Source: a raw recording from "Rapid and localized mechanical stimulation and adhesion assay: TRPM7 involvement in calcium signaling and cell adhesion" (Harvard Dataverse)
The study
The authors vibrate soft gel beside human umbilical vein endothelial cells (HUVECs) with a glass probe and image intracellular calcium. One series varies gel coating; the other compares siRNA against the ion channel TRPM7 with non-targeting siRNA, to test the channel's part in mechanical signalling.

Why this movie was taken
It is one of many recordings in the siRNA series, not selected for its content. The HUVEC received TRPM7 siRNA 2 days earlier (from the file name) and sits on fibronectin-coated 20 kPa polyacrylamide at 37 C. Left: DIC. Right: same field, YPet/ECFP ratio of the Cameleon FRET sensor (higher = more calcium); log colours: blue <=1.5, cyan 2.0, green 2.7, yellow 3.7, red >=5. Brightness follows sensor fluorescence; colour in dim areas is unreliable. 40x widefield, about 0.4 µm per pixel (inferred). Twenty unevenly spaced frames: 0, 30, 60, 90, 120, 229, 234, 239, 245, 251, 259, 276 s, then every 30 s to 516 s. One stimulus is logged between frames 5 and 6 (120-229 s), while imaging was paused: the probe was set about 6 µm from the cell edge, vibrated briefly (about 207 Hz) and lifted. The vibration is not filmed and the probe's position is not logged. Fluorescence was smoothed and background-subtracted; no bleach or drift correction.

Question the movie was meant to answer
Does the calcium ratio in this cell differ before and after the stimulus, and if so where and for how long?

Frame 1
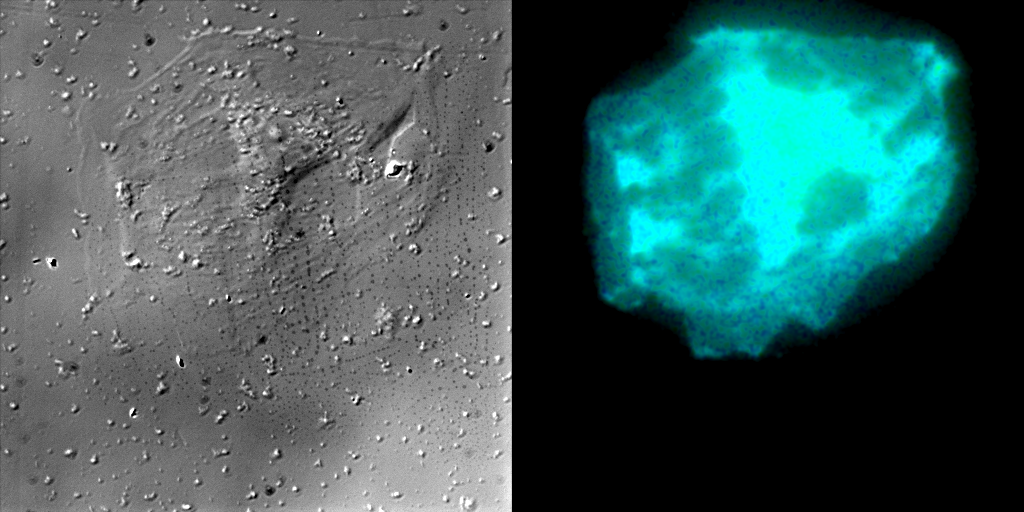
This single endothelial cell, spread flat and adherent to fibronectin on soft gel, is the kind that lines blood vessels and converts mechanical force into chemical signals. Integrins grip the fibronectin and connect through adhesions to actin, so gel movement can pull on the membrane and cytoskeleton. In endothelium generally, such pulling can open cation channels or trigger IP3-driven release from the ER, after which SERCA and plasma-membrane pumps restore low cytosolic calcium. TRPM7, a channel fused to a kinase, is one candidate entry route. The siRNA should have lowered it, though this movie does not show by how much. The coming vibration tests whether this cell's calcium still responds.

For now the cell appears to be at rest. Cameleon reports a ratio near 2 across the well-labelled body, with no wave or steep gradient, so pumping and leak are probably balanced. One angular corner holds a tiny spot of slightly higher ratio, which a single frame cannot distinguish from noise. The granular, organelle-rich centre carries much of the sensor signal, while the thin margins carry less. The dim oval beside it may be the nucleus excluding the sensor; its low brightness means less sensor, not less calcium.

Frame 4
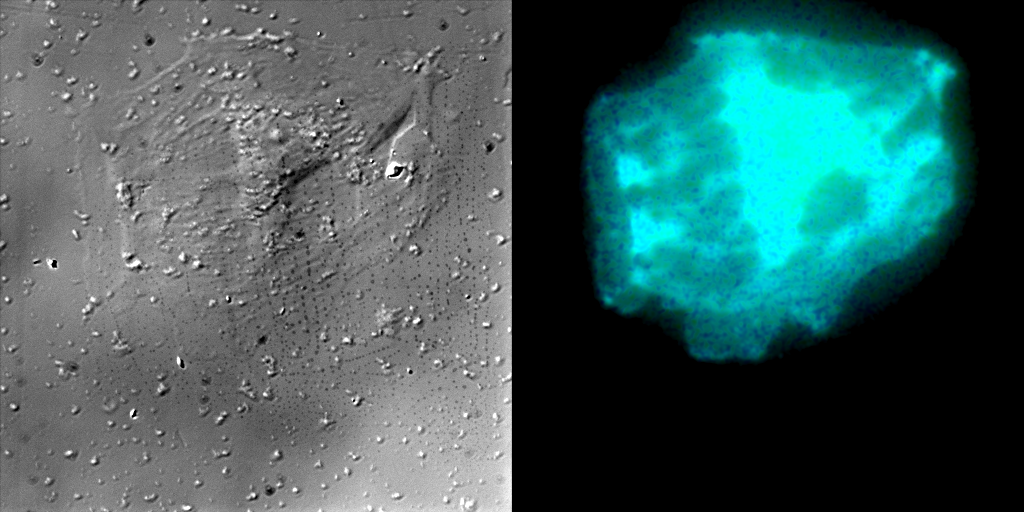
The cell stays in its resting calcium state while its outline is already being remodelled. This is the fourth pre-stimulus sample (90 s on the recording's schedule). Cameleon still reports a ratio near 2 across the well-labelled body, and the fine speckle changes from frame to frame without building into a wave or oscillation. Leak into the cytosol and removal by pumps therefore probably remain balanced, although a spike lasting only a few seconds could fall between samples.

The upper flank leading to the angular corner draws in at every sample, by nearly 3 µm since the start. Adhesions along it are probably yielding to actomyosin tension. This belongs to the cell's own unstimulated behaviour and proceeds without a visible calcium change in the body.

The slightly higher ratio at the angular corner (about 2.2) recurs in every sample, so it is not single-frame noise. It could be a small, sustained calcium elevation near an adhesion, but an optical or background-subtraction offset at this edge is equally possible. It precedes the vibration and belongs to the baseline.

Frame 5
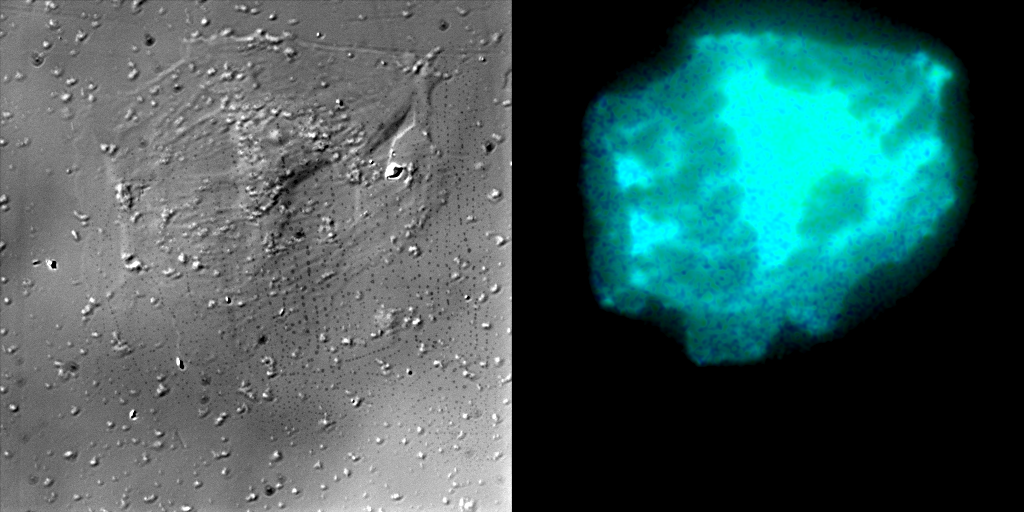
The cell ends its pre-stimulus baseline with calcium still at rest but its margin in motion. This is the fifth sample, 120 s on the recording's schedule and the last before the vibration. Cameleon stays near a ratio of 2 across the well-labelled body, with no wave, spreading front or sustained local rise. The dim probable nucleus is unchanged within sample-to-sample flicker. Leak and pumping therefore probably remain matched at the sampled times.

The upper flank beside the angular corner is now about 4 µm inside its starting position, while the lower lobe has edged outward by roughly 1 to 3 µm. The cell is probably shifting its balance of contraction and protrusion on its own, so later movement of these edges cannot simply be credited to the stimulus.

The small high-ratio corner persists without growing. Five steady samples make a usable calcium reference, but they cannot show how much TRPM7 remains. Because imaging now pauses until 229 s, a response that rose and was cleared quickly during the gap would go unseen.

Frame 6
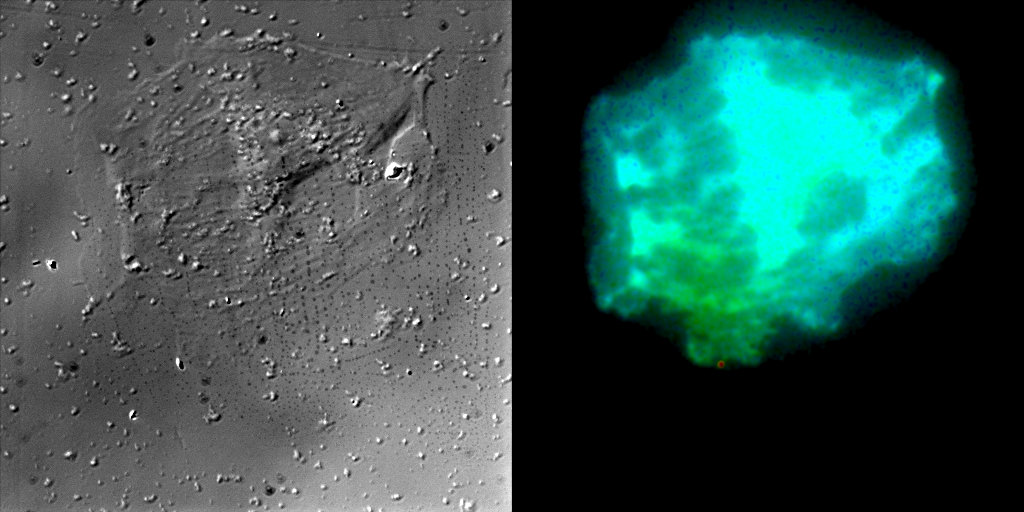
The cell now has a local calcium rise in its protruding lower lobe, in the first sample after the vibration (229 s on the recording's schedule). Cameleon climbs there from about 2 to about 2.4, reaching 2.5 to 2.6 in places. The rise falls to half within roughly 35 to 45 µm and almost vanishes by 100 µm, so the far side and probable nucleus stay near baseline. The lobe is dim, but it read baseline at similar brightness before, so a real rise is likely. A tiny new rim spot at the top of the ratio scale is less trustworthy and could be debris caught at the edge.

The gradient suggests calcium enters or is released near this edge, then is buffered and pumped away as it spreads inward. Debris on the gel just beyond the lobe was cleared or rearranged during the pause, far more than elsewhere, so the probe very probably worked here. Stretch-opened channels, IP3-driven ER release or slight membrane damage could each be the source, and residual TRPM7 could contribute. One sample cannot tell a starting wave from a fading one.

The upper flank and angular corner have drawn in a further 3 µm or so during the pause, continuing the earlier retraction at much the same pace. The corner's ratio is barely changed.

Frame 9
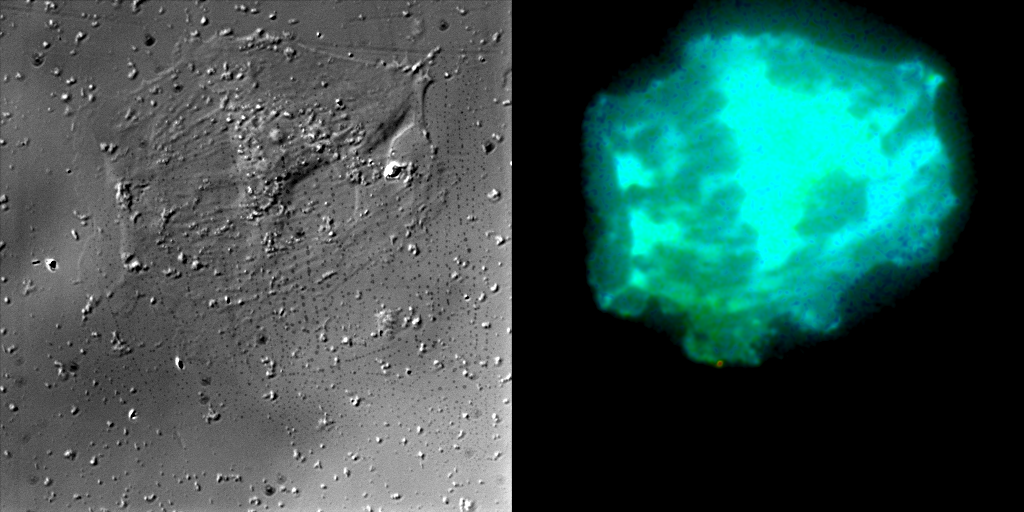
The cell is now clearing the local calcium rise, so the first post-stimulus sample caught a fading signal rather than the start of a wave. These four samples span only about 16 s on the recording's schedule (229 to 245 s). Over them the lower lobe's excess ratio falls from about 0.44 to 0.27, and the adjoining cytoplasm falls in step. Deeper cytoplasm, some 60 to 80 µm from the lobe tip, holds its much smaller excess almost unchanged, so the gradient flattens. No front reaches the far side. The probable nucleus sits only about 0.03 above its baseline and does not change.

Removal near the source therefore now exceeds supply. SERCA and plasma-membrane pumps probably do much of this, while calcium diffusing inward from the lobe would help both to drain it and to sustain the deeper cytoplasm. The decline argues against a large, still-open membrane wound but not against one that resealed. It does not separate channel entry from ER release, and the true peak probably fell in the imaging gap.

The cell's outline barely moves over so short a span. The high-ratio corner creeps up slightly, from about 2.26 to 2.32, too little at a moving edge to call a calcium response.

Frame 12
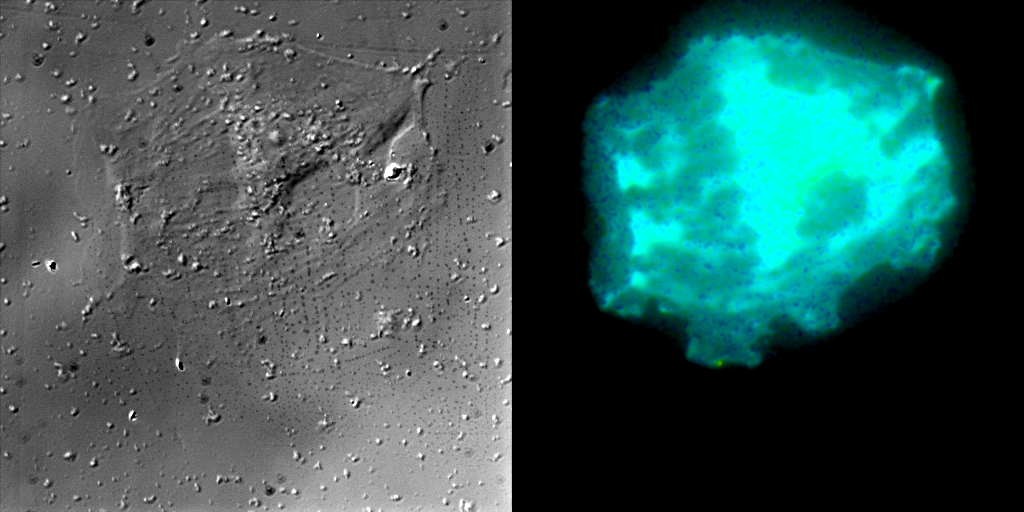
The cell has now largely returned to its resting calcium level, completing the recovery it had begun. On the recording's schedule these samples run from 245 to 276 s. The lower lobe's excess ratio is about 0.20 at 251 s and 0.13 at 259 s, still nearly a third of that in the first post-stimulus sample, and is almost gone by 276 s. The lobe has been losing its excess with a half-time of roughly 20 s, and the remaining difference between lobe and deeper cytoplasm disappears as it does so. The visible part of the response therefore lasted under a minute, though its onset and peak are unknown.

Any entry at the edge has probably stopped or is now matched by pumping. Only the tiny rim spot remains raised, and it has dropped as well, which fits a real local component but does not prove one. Low-ratio speckle reappears in the lower cytoplasm only because the ratio there is returning to rest. It stays below its pre-stimulus amount, so there is no undershoot.

The lobe stays spread, with no sign of lasting injury, while the upper flank draws in by about another micrometre. Recovery alone cannot identify the calcium source or TRPM7's share.

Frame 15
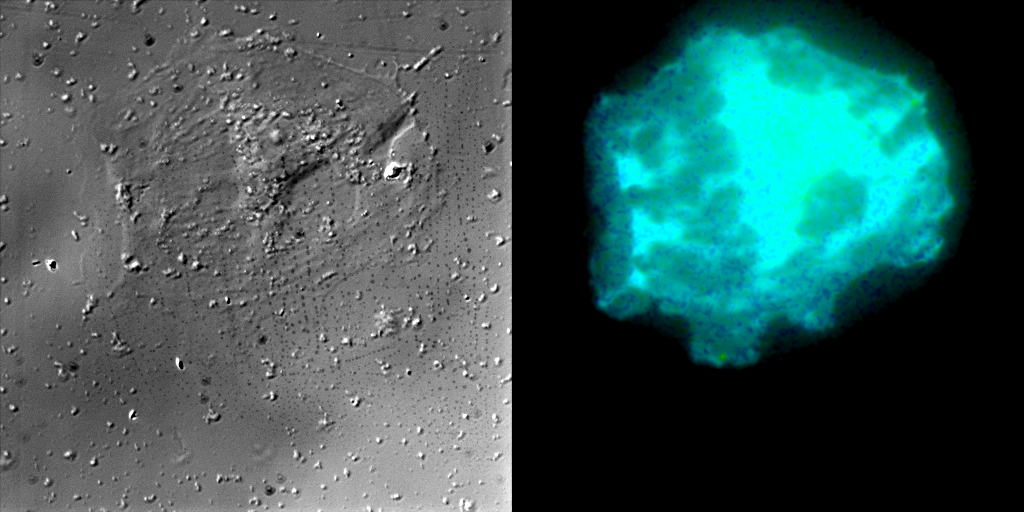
The cell's angular corner now gives way more quickly while cytosolic calcium stays at rest. On the recording's schedule these samples span 276 to 366 s. The tip largely holds until about 306 s, jumps inward by several micrometres by 336 s and moves further by 366 s, where DIC shows the edge drawn back and a thin strand left outside it. The step suggests that adhesions at the tip slipped or released under actomyosin tension. The neighbouring flank was already retracting before the vibration, so this looks like an acceleration of ongoing remodelling, though some contribution from the stimulus cannot be excluded. Meanwhile part of the upper margin, away from this corner, starts to push outward.

Cameleon stays near 2 across the body, with no second wave, so any calcium trigger would have to be local or too brief for 30 s sampling. The corner's high-ratio spot broadens before the step, reaches about 2.4 to 2.5, then travels inward with the tip. That weakens a stationary optical artefact, though an edge or motion artefact remains possible.

The lower lobe stays recovered. Its rim spot is fainter and now lies about 3 µm inside the edge, as if carried inward. Low-ratio speckle returns to about its pre-stimulus amount, and the body ratio shows no downward drift.

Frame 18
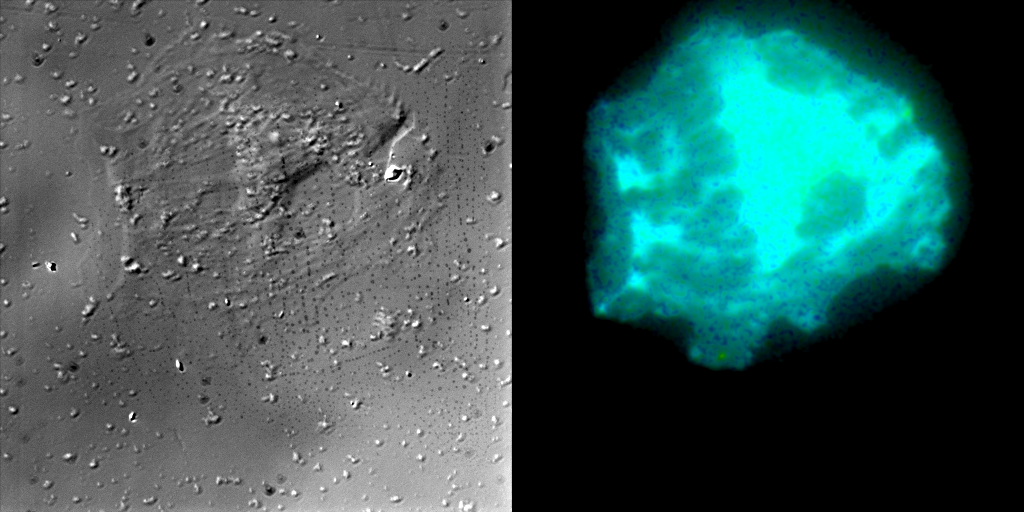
The cell keeps withdrawing its angular corner and extends its upper margin elsewhere, while its cytosolic calcium stays at rest. On the recording's schedule these samples span 366 to 456 s. The tip creeps inward by up to about 2 µm per sample, slowing after 426 s. Its pointed end shortens into a blunter edge, and the adjoining upper flank is drawn in with it. Further along, the upper margin opposite this corner advances by about 5 µm as a thin, ragged sheet. This suggests actomyosin tension is peeling one set of adhesions while actin-driven protrusion builds a new edge, though neither actin nor adhesions are labelled. The flank's retraction began before the vibration, so ordinary remodelling is the simpler explanation.

Cameleon stays near 2 across the body. A faint tint beside the probable nucleus is a few hundredths above its pre-stimulus value, as it has been since imaging resumed, which is too small to call a calcium signal. The edge movements therefore proceed without a sustained cell-wide calcium rise. The high-ratio spot rides inward with the tip and looks more diffuse, so it belongs to this edge; thickening or motion there could still distort the ratio.

The lower lobe narrows slightly but stays near baseline apart from its small spot, so no second response is visible about three minutes after its recovery.

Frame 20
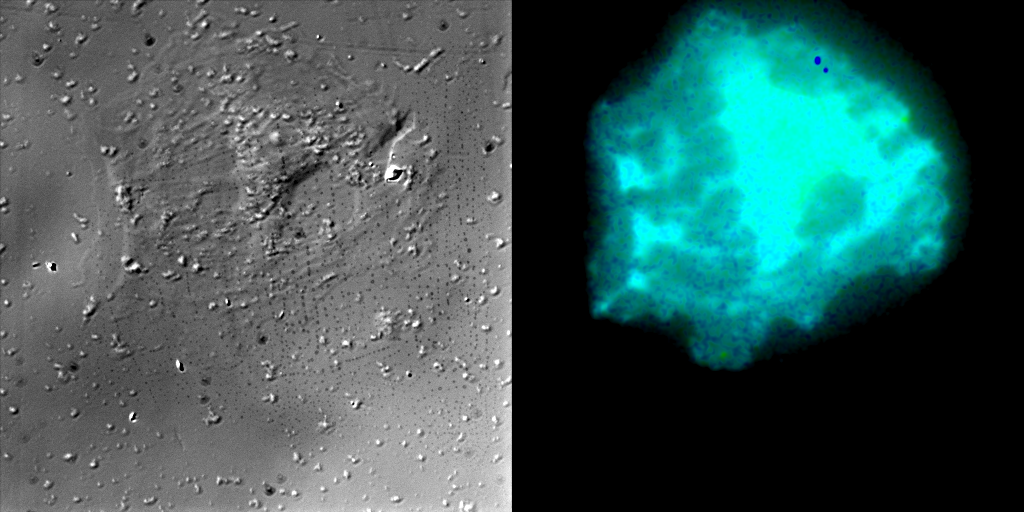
The cell ends the recording with resting cytosolic calcium, its angular corner nearly stalled and its upper margin still advancing. The tip draws in only slightly at each of the last two samples, which fits a retraction running down as tension or weak adhesions are used up. Over the same minute the upper margin opposite this corner gains about 4 µm more, so protrusion now outweighs withdrawal along the top of the cell. The corner's high-ratio spot still rides with the tip and strengthens to about 2.45, so the diffuse look noted earlier was not a lasting trend.

Cameleon stays near 2 across the body, and the tint beside the probable nucleus remains only a few hundredths above its starting value. Two sharp low-ratio dots appear only in the final sample, more likely an artefact than calcium loss. The lower lobe narrows a little more, its spot faint, with no second response.

The ratio therefore differed only locally and transiently: it was raised near the lower lobe after the stimulus, with nearly a third of that excess left 30 s after imaging resumed and almost none by 47 s. This shows that the siRNA-treated cell could still raise calcium, but not whether residual TRPM7 or another route supplied it; that needs control cells and a measure of knockdown.

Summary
This endothelial cell holds cytosolic calcium low by balancing leak against pumps, while its adhesions and actomyosin set its outline. From 0 to 120 s on the recording's schedule, Cameleon stays near 2 across the well-labelled body. In the first sample after the vibration (229 s), calcium is raised in the lower lobe to about 2.4, at most 2.5 to 2.6 apart from a rim spot, fading over some 40 µm into the adjoining cytoplasm and sparing the far side. Debris just beyond this lobe was displaced during the pause, so the probe very probably worked there. The lobe's excess halves in about 20 s, is nearly a third by 259 s and is almost gone by 276 s, while deeper cytoplasm declines later. Buffering, diffusion and pumping by SERCA and plasma-membrane pumps probably explain this; the source could be stretch-opened channels, ER release or a brief membrane lesion.

No second rise follows up to 516 s. The upper flank beside the angular corner retracts from the first samples, about 4 µm before the stimulus, speeds up between 306 and 336 s as the corner slips, and slows after 426 s. From about 336 s another stretch of upper margin protrudes, by about 9 µm in all.

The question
Yes, for this cell, within the sampling. The five samples from 0 to 120 s are steady, whereas 229 to 259 s show a rise in the lower lobe and adjoining cytoplasm. It is almost gone by 276 s, so the visible response lasts between 30 and 47 s. Averaged over thirds of the cell, the ratio rises about 12% nearest the lobe, 3% in the middle and under 1% at the far end, which counts as a local response by the criterion used with an earlier version of this assay (PMC3203865). A tiny rim spot, absent at baseline, persists to 516 s, but it could be trapped debris. The angular corner's high ratio predates the stimulus; its later increase, from 2.2 to as much as 2.5, accompanies edge retraction and is weak evidence for calcium.

Onset, peak and total duration are hidden by the 120 to 229 s gap. Without an unstimulated control, vibration is the very likely cause but not proven, and TRPM7's role is untested by one cell.

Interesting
1. The calcium rise stays near one lobe in every post-stimulus sample. In untreated HUVECs under a similar probe, about 20% of responses were local and 80% global, and blocking stretch-activated channels, ER stores, phospholipase C or myosin light-chain kinase each shifted most cells to local (PMC3203865). A local rise is therefore not a signature of TRPM7 loss. Another TRPM7-siRNA cell in this dataset (2011-05-11, cell 8) shows calcium spreading from one end across the whole cell. Confidence that the filmed response is local is high; a wider, earlier wave may have passed unseen. Imaging continuously through vibration, with external calcium removed or ER stores emptied, would test the source.

2. One part of the upper edge protrudes while the angular corner withdraws. The cell may be repolarising, and the corner side of this began before the stimulus. Confidence is high for the shape change and low for any link to vibration. Labelled actin and paxillin, with sham-stimulated cells, would test it.

3. A high-ratio spot travels with the retracting corner, and another near the lobe's rim moves inward after 306 s. They could be small calcium domains at strained adhesions, ratio errors at edges or, for the rim spot, trapped debris. Confidence in calcium is low. A calcium-insensitive Cameleon and a membrane-targeted sensor would distinguish these.

